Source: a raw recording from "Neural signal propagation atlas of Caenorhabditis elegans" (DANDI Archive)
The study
The authors activate single head neurons of immobilized, awake C. elegans with a cell-sized two-photon spot, usually about every 30 s, while imaging calcium across the head, to measure how activity passes between neurons and compare this with the anatomical wiring.

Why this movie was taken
It is one stretch of one of many recordings (113 wild-type-background animals) collected to build the atlas; it was not chosen for its content. The animal is an L4 larva, strain AML462, with nuclear GCaMP6s (brighter = more calcium) and the light-activated actuator GUR-3/PRDX-2 in its neurons. Left: fluorescence; small spots are neuronal nuclei, much larger blobs probably not neurons. Right: change relative to the first 7 s, orange up, blue down, saturating at ±61%, each frame averaged with the one before. A ring marks the laser's aim from 3 s before each pulse, red during it: AINL at 7.6-8.1 s, ASJL at 39.2-39.7 s. Clip 0-58.99 s, 2 volumes/s; each frame is a maximum depth projection, so depth is lost. Motion and bleaching are uncorrected: movement gives paired orange and blue edges. A flash only during a pulse can be artefact. Scale not recorded.

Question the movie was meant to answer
Does calcium change in the targeted neuron or in other neurons around each pulse, and if so where, when and in which direction?

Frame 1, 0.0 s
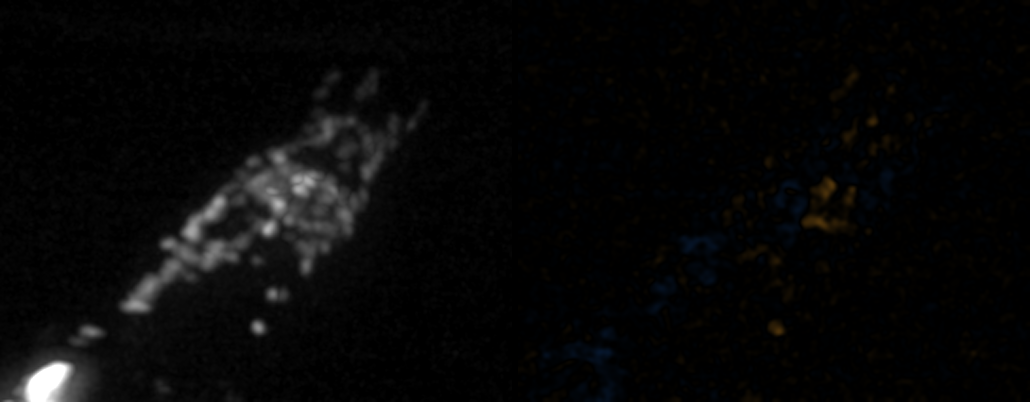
The head ganglia of an immobilized, awake L4 worm are at rest between stimuli. These crowded neurons surround the pharynx and send processes into the nerve ring, where they signal by synapses, gap junctions and released neuropeptides. Many C. elegans neurons use graded voltage changes. Nuclear GCaMP6s reports calcium from each cell body, so it probably lags and smooths electrical activity and hides the wiring itself.

The experiment will first activate AINL, an interneuron, then ASJL, an amphid sensory neuron known from other work for chemosensation, light sensing and peptide release. Light acting through GUR-3/PRDX-2 should depolarize the target and let calcium in; downstream cells may then rise or fall, depending on their receptors and coupling.

No pulse has been given yet. The nuclei are packed most densely in the ganglia, with a few scattered outliers; their differing brightness mixes calcium with reporter level, and the very bright large body is probably not a neuron. A cluster in the dense region sits modestly above its 7 s average, with lower signal beside it and toward the tapering end. This could be ongoing spontaneous activity, but the adjacent opposite changes also suit slight movement, so I would not yet call it signalling.

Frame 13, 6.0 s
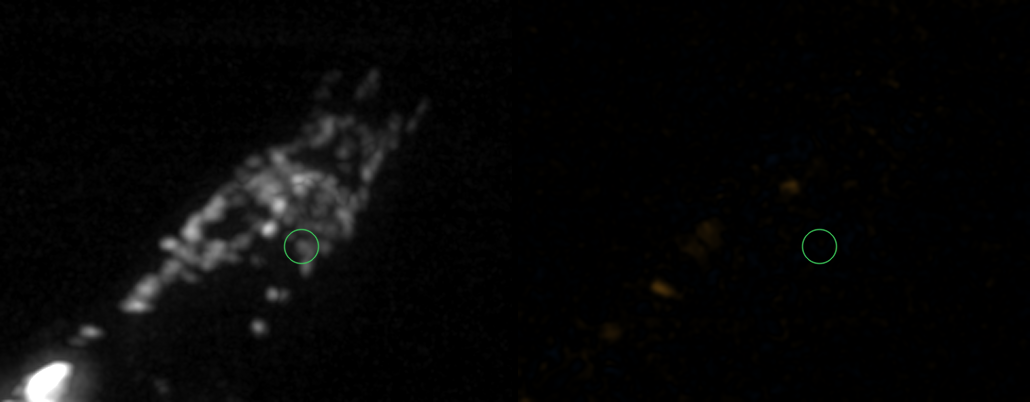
The head network stays near its resting state, and AINL is still unstimulated: the ring now marks the laser's aim, but the pulse is over a second away. The target region shows no clear calcium change, so it offers a quiet baseline for judging a response.

The raised cluster in the dense ganglion largely faded within 1-2 s. Nuclear GCaMP6s usually clears more slowly than that after a strong calcium rise, so this brief patch, with opposite changes beside it, now looks more like slight movement than a burst of activity, though a small spontaneous fluctuation is possible.

Nuclei along the strand leading to the large bright body dipped, rose, dipped and are now modestly up again, along with one nucleus in the main ganglion. Such reversals within a second or two are shared across the head and reach even isolated nuclei, whose total signal wavers by about a tenth while their centres hardly move. They therefore suit each sweep catching the nuclei at slightly different depths, or a small movement in depth, better than sideways shifts or calcium. They cannot be AINL's effect, and brief changes of this size after the pulse should be read cautiously, while slower ones that outlast the flicker deserve more weight.

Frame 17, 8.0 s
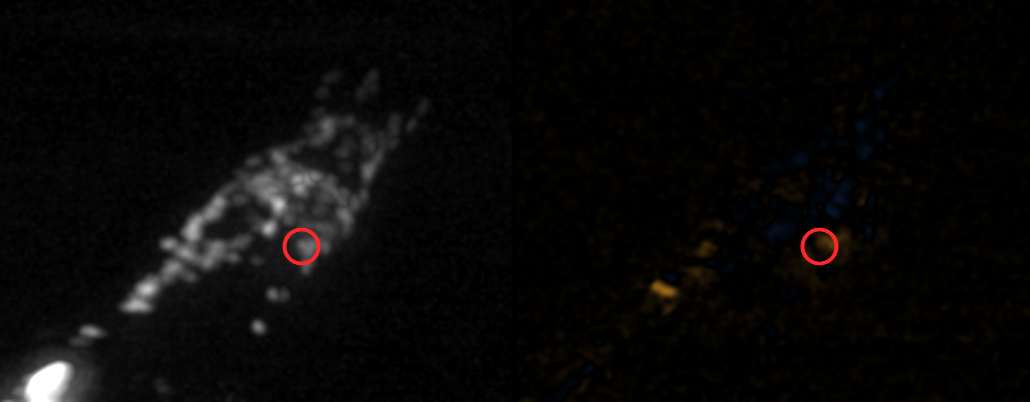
AINL is now being stimulated, and the target region brightens modestly. In pharyngeal I2 neurons, GUR-3 and PRDX-2 mediate calcium responses to light and hydrogen peroxide, so the pulse is probably driving depolarization and calcium entry here too. The rise is off-centre in the ring and spills past its far edge, where a faint patch was already present just before the pulse. It could be early calcium entry, pulse artefact or a slight shift; only persistence after the light ends would favour calcium.

The lower signal in neighbouring nuclei is not evidence that AINL inhibits them, because much of it appeared by 7.5 s, before the light. Drift or an ongoing spontaneous decline fits better.

One nucleus in the posterior strand has strengthened fairly steadily since 6.0 s while the cluster beside it faded. My earlier account of quick, shared reversals therefore no longer covers this cell. Its rise also predates the pulse, so it is probably spontaneous activity or slow displacement, the latter hinted at by the small dip along its edge.

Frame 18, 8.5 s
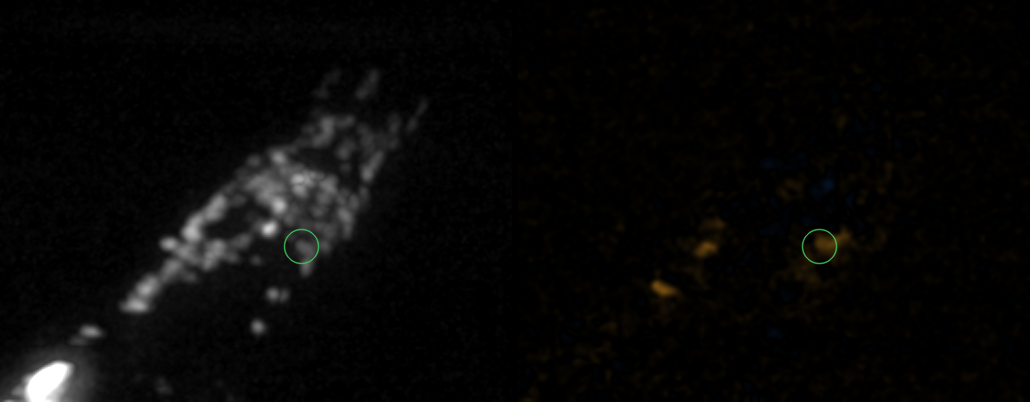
The light on AINL has ended, and whether calcium entered it remains unresolved. Signal at the target stays raised in the change map, but that map averages in the pulse frame. In the unaveraged fluorescence, the nucleus is dimmer than during the light, so some of the earlier brightening was probably pulse artefact. A small GCaMP6s rise could still lie underneath, since the nuclear reporter lags entry at the membrane; the next second, free of the pulse frame, will be a better test.

The dips in neighbouring nuclei have largely faded. Such a rapid recovery suits movement or flicker better than lasting inhibition, in keeping with their start before the light.

In the posterior strand, the nucleus that was already rising stays up, and nuclei slightly nearer the ganglion now look modestly higher. They could be receiving signals from AINL, but elevation here began before the pulse, so ongoing spontaneous activity or slow displacement is at least as likely.

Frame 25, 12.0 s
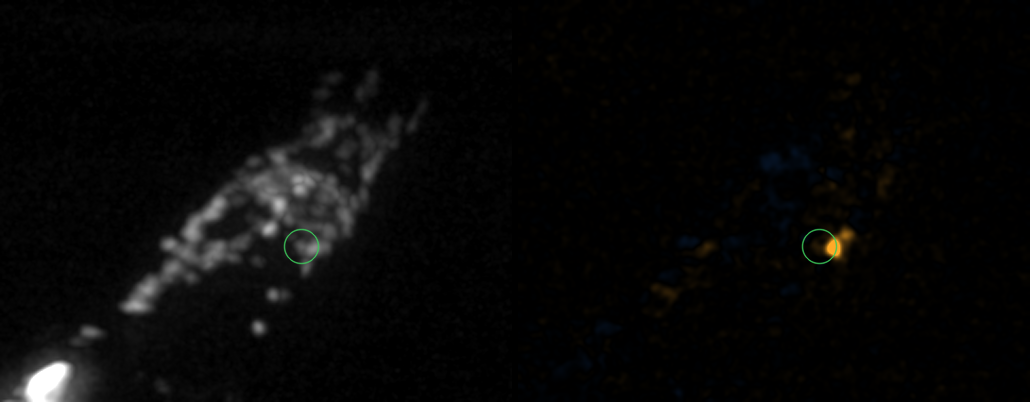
A nucleus at the edge of the targeted spot now shows a strong calcium rise, the first convincing response after the pulse. The brightening during the light had nearly gone by 9.0-9.5 s, so it was mostly pulse artefact. A new signal appears faintly at 10.0 s, is strong by 11.0 s and is at or near saturation by 11.5-12.0 s. It persists, the nucleus also brightens in the fluorescence, and no matching dip borders it, so movement is unlikely.

The delay of about 2-3 s probably reflects slow GUR-3/PRDX-2 signalling plus calcium build-up in the nucleus. The cell could be AINL, slightly off the aim, or a close neighbour activated directly or by AINL; depth is lost, so I cannot tell. The patch just beyond it also strengthens, but it predates the pulse and may include spillover.

The posterior strand nuclei fade as this cell rises, so they do not look like followers of it. Weak dips in the ganglion are too small and variable to call inhibition.

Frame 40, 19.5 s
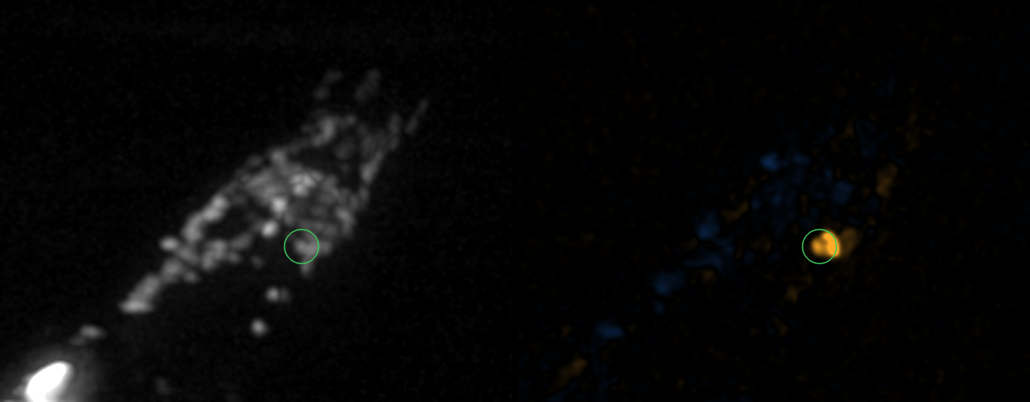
Calcium stays high beside the target about 11 s after the light, and a second, slower rise has joined it. The first nucleus still saturates the change map, but in the fluorescence it has already eased from a peak near +185% at about 13 s to about +135%, so it is past its peak and declining slowly. Lingering depolarization, GUR-3/PRDX-2 signalling or slow calcium clearance could all slow the fall.

Nearer the aim's centre, a patch that was only faint at 12-14.5 s strengthens from about 16 s and is strong by 19.5 s, at about +60%. A notch separates it from the first signal, and no dip appears on the far side as a shift would leave, so it is probably a second nucleus. It could be AINL responding late, or a neighbour recruited through synapses, gap junctions or stray light. The patch beyond the first cell stays modestly raised.

A pair of nuclei at the ganglion's far edge stays low throughout, so my "variable" no longer fits them. The dimmer one, now about 40% down, was already falling by 4-5 s, before AINL's light, so inhibition by AINL is a poor explanation for how it began. General bleaching is also unlikely, because the head as a whole keeps its brightness; a spontaneous decline or slow displacement fits better. A strip at the anterior edge is rising gradually, to about +25%.

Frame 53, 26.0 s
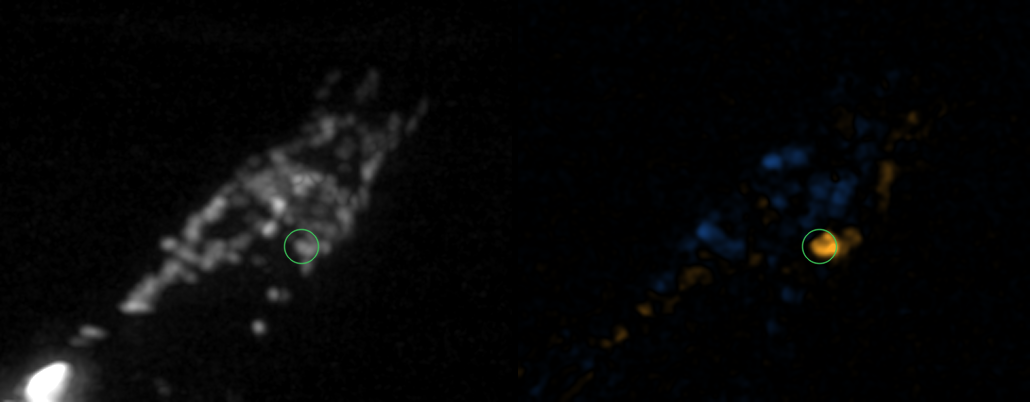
Calcium stays high at the target about 18 s after the light, but the response is passing from one cell to another. The first nucleus, at the outer edge, has fallen to about +80%, less than half its peak, even though it kept the change map near saturation until about 21.5 s; calcium is probably being pumped out as the GUR-3/PRDX-2 drive wanes. The signal nearer the aim's centre has meanwhile climbed to about +80%, so the two are now nearly equal. The notch between them is less distinct by 26.0 s, but their centres lie about one nuclear diameter apart while the surrounding tissue has hardly shifted sideways, so one displaced cell cannot explain both. The patch beyond them is beginning to strengthen, to about +45%.

The far-edge pair remains low, and a nucleus in the ganglion's posterior part has sunk steadily since about 13 s to some 30% down. These dips could reflect falling spontaneous activity or slow displacement; inhibition is possible, but general bleaching is unlikely while most nuclei hold their brightness. The anterior strip stays about 30% up. Posterior strand nuclei switch from low to mildly raised by 26.0 s, a brief shared reversal that suits flicker in sampled depth better than signalling from AINL.

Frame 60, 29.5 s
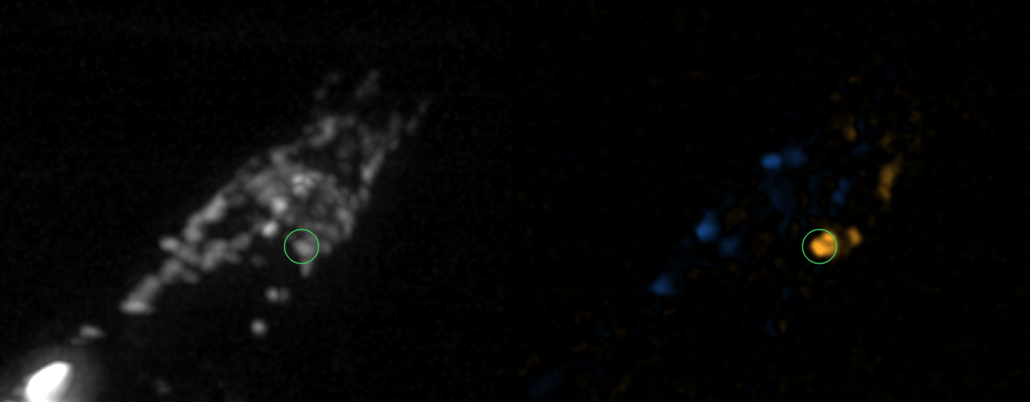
About 21 s after the light, calcium remains high at the target, but the balance has moved inward. The outer nucleus, where the response began, is down to about +60%, while the part nearer the aim's centre is at its height, near +90%. Two lobes are distinguishable again, as expected of two neighbouring nuclei with different time courses. The first is probably clearing calcium while the later one is still driven, either by AINL, by its own GUR-3/PRDX-2, or because it is AINL itself responding slowly.

The patch beyond them has become a distinct spot and climbed from about +30% at 23-24 s to about +75%. This is a third, late rise at the AINL site. Recruitment through synapses, gap junctions or peptides could produce it, as could a slow direct effect of stray light; depth is lost, so neither can be chosen. An elongated strip at the ganglion's anterior edge has also risen gradually since about the time of the pulse, to nearly +50%. It has no step timed to the light, so slow displacement or ongoing activity could explain it.

The far-edge pair and the posterior ganglion nucleus stay low, and a posterior strand nucleus that was raised around AINL's pulse has sunk gradually to about 25% down. Inhibition remains possible, but nothing ties these dips to AINL. The posterior strand's mild rise vanished within half a second, consistent with flicker rather than calcium.

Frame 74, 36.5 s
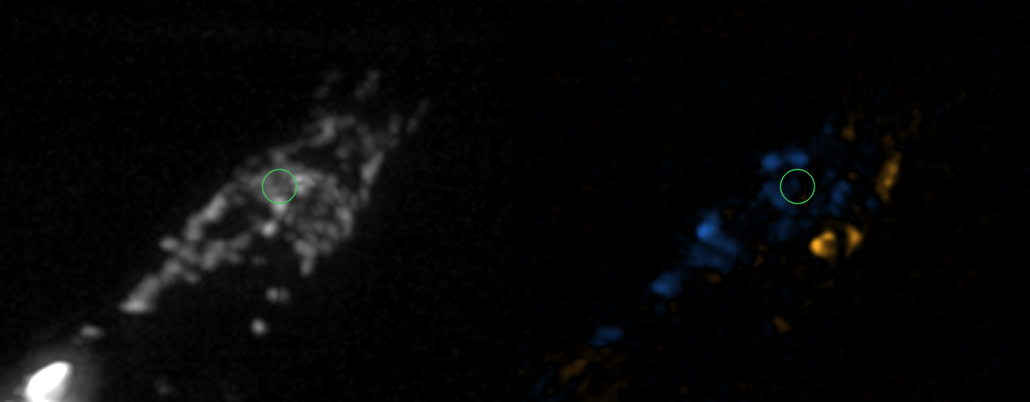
The AINL-site response is declining slowly and outlives the 30 s stimulus interval, so the network will not be fully at rest when ASJL is activated. About 28 s after the light, the inner nucleus is still strong at about +70% but past its height, and the outer one is down to about +35%. Calcium is probably being cleared gradually as the GUR-3/PRDX-2 drive wanes.

The spot beyond them is now as strong as the inner nucleus: it roughly doubled its baseline fluorescence by 31-33 s and still stands near +90%. Neighbouring tissue shifts sideways far too little to create such a change, so a third cell, recruited late, probably contributes. Its faint rise before the AINL pulse was within flicker. Its broader outline at 36.5 s, behind a dark gap, may be displacement.

The ring has moved to ASJL, over 2 s before its pulse. Its target is near baseline or slightly low, with lowered nuclei around it, so these dips cannot be ASJL's effect. The far-edge pair and posterior ganglion nucleus remain low; dips beside the latter widen and shrink between moments, which suits flicker or movement better than spreading inhibition. The steady dips could be reduced activity or slow displacement, since the head as a whole has not bleached. The anterior strip has climbed further, to nearly +60%.

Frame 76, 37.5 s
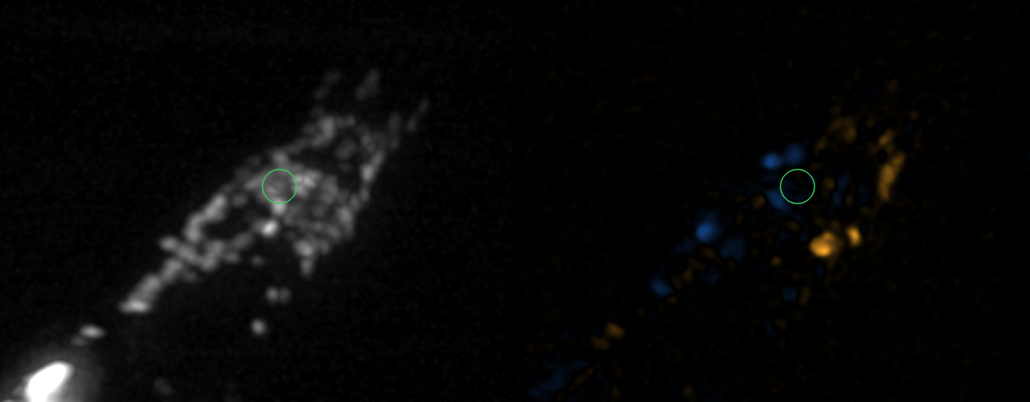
ASJL is still waiting for its pulse, nearly 2 s away, and its target region has moved from slightly low to about baseline. The shallow dips around it and along the posterior ganglion also fade together within a second, while weak rises appear between them and two small isolated nuclei show side-by-side rise and dip. Such a broad, simultaneous change across many cells suits a small tissue shift better than release from inhibition, so the pre-pulse baseline here is uncertain by about that amount.

The far-edge pair and the posterior ganglion nucleus stay low through this shift, so their dips are more likely real dimming, from reduced activity or bleaching, though nothing links them to AINL.

At the AINL site, about 29 s after the light, calcium remains high. Its two lobes blend into one, and the spot beyond shrinks back to a compact form, so its broadening at 36.5 s was probably movement rather than growing activity.

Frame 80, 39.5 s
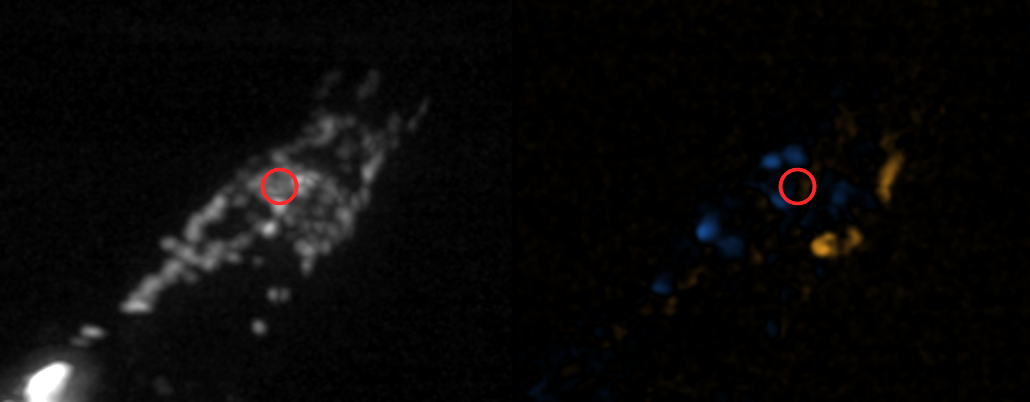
ASJL is now receiving its light pulse, but shows no clear calcium response yet. In the fluorescence the anterior inner edge of the aim brightens by about a third, with less at its centre. That is larger than the usual flicker there, but it coincides with the light and a slight brightening of the whole background, so pulse light may account for it. Only what persists afterwards can be read as calcium, since GUR-3/PRDX-2 signalling and nuclear calcium build-up took 2-3 s at the AINL site.

A dip just anterior to ASJL is prominent during the pulse, but that spot has been about 25% below its start since at least 30 s, so it is not evidence of inhibition by ASJL. The far-edge pair, close to this target, and the posterior ganglion nucleus also entered the pulse already low.

About 31 s after its own pulse, the AINL site remains raised, and the late-recruited spot beyond it has begun to weaken. The site breaks into uneven lobes and a faint bridge joins it to the spot beyond, all before ASJL's light. Small displacement on top of slow calcium clearance fits better than new recruitment.

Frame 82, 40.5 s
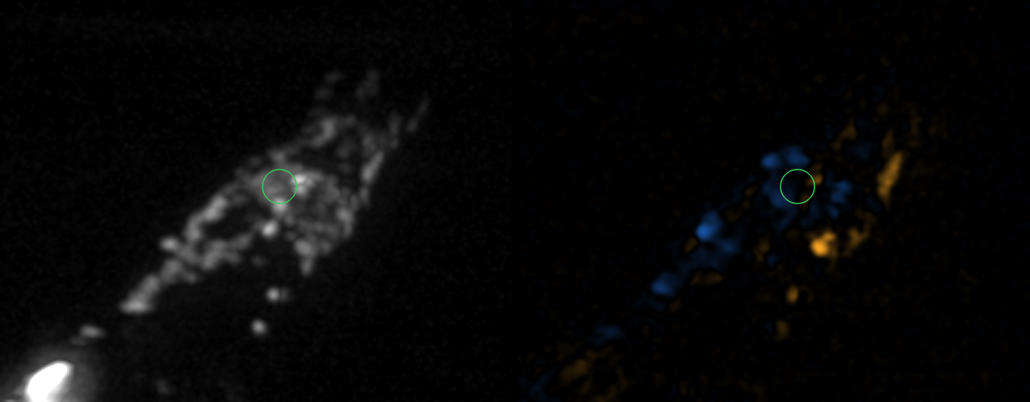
A nucleus on ASJL's anterior side has brightened about 1 s after the light, the first candidate response to this pulse. The faint sliver inside the aim lasts into 40.0 s, where the map still averages in the pulse frame, then mostly fades by 40.5 s, as expected of pulse artefact. The small spot just outside the aim's anterior edge behaves differently: its nucleus, steady for the previous 10 s, gains about 25-30% by 40.0-40.5 s in the unaveraged fluorescence, after the light is off. It could be ASJL lying off-aim, or a neighbour driven by stray light or by ASJL. The rise is faster than at the AINL site, so a tiny twitch at the pulse must also be considered; only persistence would separate these.

At 40.5 s many cells change together: dips widen around ASJL and along the posterior ganglion and strand, while two isolated nuclei rise. Such abrupt, scattered changes suit flicker or tissue movement better than inhibition spreading from ASJL, and the isolated nuclei are the main reason to keep a twitch in mind.

The AINL site contracts to a bright core and the spot beyond smears into a streak in the same half-second, so this is probably displacement too, rather than renewed activity.

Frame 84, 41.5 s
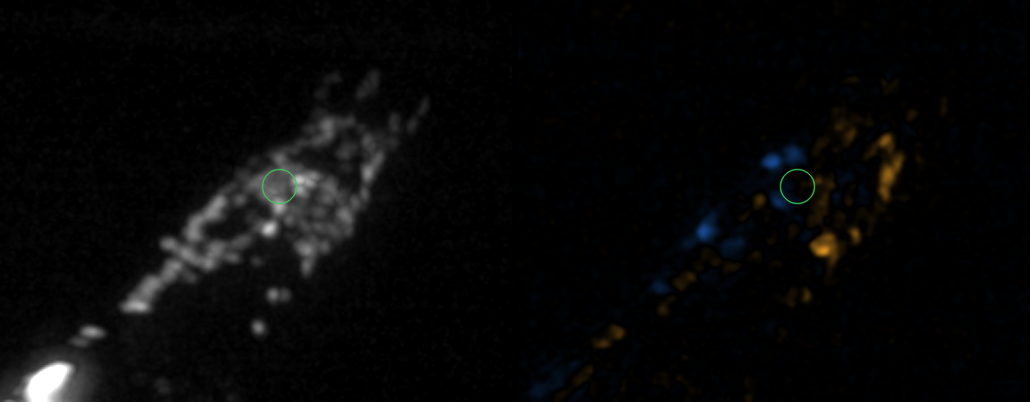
The nucleus on ASJL's anterior side keeps its calcium signal nearly 2 s after the light, and a second nucleus beside it may be starting to respond. The first stays about 25% up through 40.5-41.5 s in the unaveraged fluorescence, so it is not pulse artefact. In the change map it merges at 41.5 s into a faint, patchy band running from the aim toward the AINL site, because a neighbour in that band now rises as well, by about a quarter over its earlier level. ASJL off-aim plus a neighbour, or two neighbours, could be responding through direct light, synapses or gap junctions. The aim's centre is still near baseline.

Other changes in this half-second are less informative. Posterior strand nuclei turn from low to mildly raised, and the signal in one isolated pair moves from one side to the other, which suits flicker or a small tissue shift. The far-edge pair and posterior ganglion nucleus stay low, as they were before the pulse, so they give no sign of inhibition by ASJL.

The AINL site remains raised but less intense, with a tail and a compact neighbouring spot, consistent with slow calcium clearance plus displacement. The anterior strip also stays raised, as it was long before ASJL's light.

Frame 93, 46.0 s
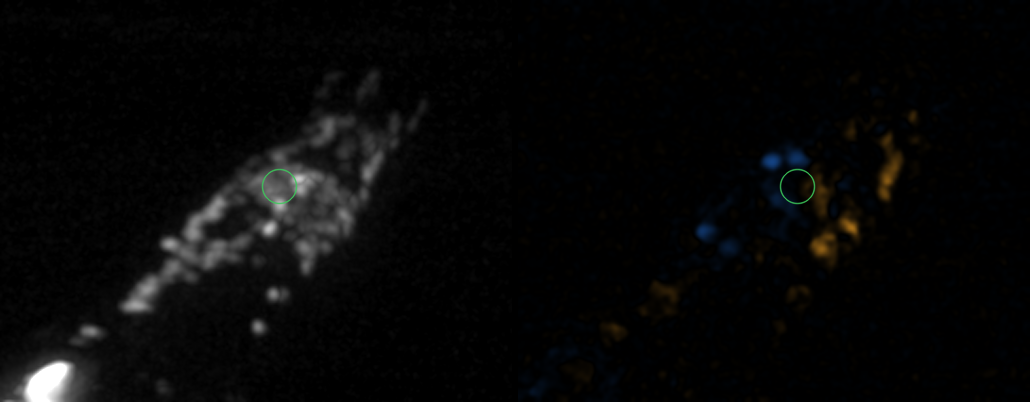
Calcium rises now spread through several nuclei beside ASJL, starting within about 5 s of its light. The first, on the aim's anterior side, is still raised but easing. The second, in the band toward the AINL site, peaks near +45% at 42-43.5 s and partly fades. A third, at the aim's anterior edge, was flat for 10 s before the pulse and has climbed from about 42 s to about +15%. The aim's centre stays near baseline, so the responding cells are ASJL off-aim, its neighbours, or both. Each change is compact, and sideways drift of under a tenth of a nuclear diameter explains only a few per cent, so calcium is now likelier than displacement, though a shift in depth is not excluded.

At the AINL site, the older signals keep weakening, consistent with calcium clearance. The arc seen at 44.0 s is the fading spot overlapping a different nucleus beside it, which gains some 35-40% between 43 and 45.5 s and is the brighter spot by 46.0 s. It could be recruited after ASJL, but it lies near AINL, brightened briefly after that pulse too, and may be active on its own.

The far-edge pair stays low, while the posterior ganglion nucleus partly recovers by 46.0 s, which argues against bleaching alone there. A posterior strand nucleus also rises, from about 20% down to 20% up; it made a similar swing before AINL's light, so neither can be credited to ASJL.

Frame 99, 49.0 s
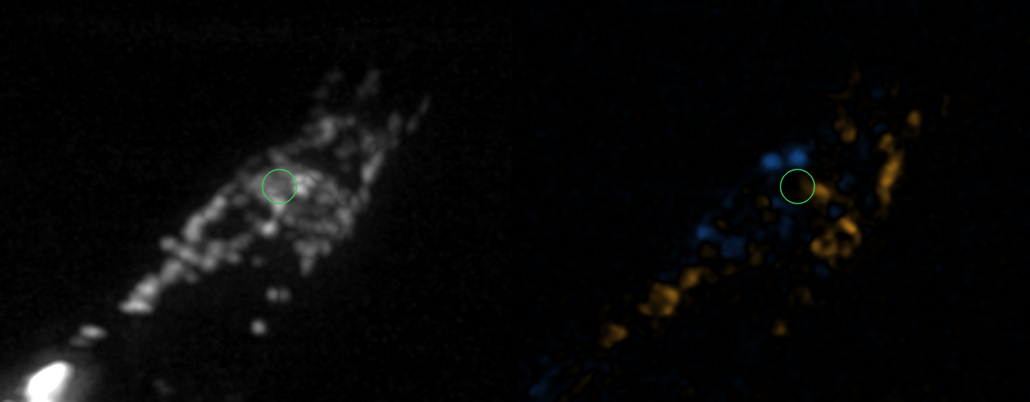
About 9 s after its light, the nuclei beside ASJL still carry raised calcium, and the balance among them is changing. The one at the aim's anterior edge has climbed to nearly +30% once flicker is averaged out, while the two that rose first are lower than at their peaks. A nucleus farther anterior, about 25% low for at least 10 s before the pulse, has risen since about 42 s to some 30% above its start. This order, outward from the aim over several seconds, would suit activity passing from ASJL or its neighbours, but slow direct effects of light or ongoing activity could also produce it. The aim itself is only slightly above baseline.

The AINL site is still raised about 41 s after its pulse, at about +30%. From 48.5 s its core hollows out and its rim joins the spot beyond, too abrupt for clearance alone, so displacement or flicker probably contributes. The adjacent nucleus that rose at 43-45.5 s holds at about +55%.

Several posterior strand nuclei fade by 47.5 s, then rise together by 49.0 s. This strand has flipped repeatedly, including before any pulse, so flicker or movement remains likelier than recruitment.

The far-edge pair stays low. The posterior ganglion nucleus holds its partial recovery at about 20% down, and a neighbour deepens slightly; none of this can be tied to ASJL inhibition.

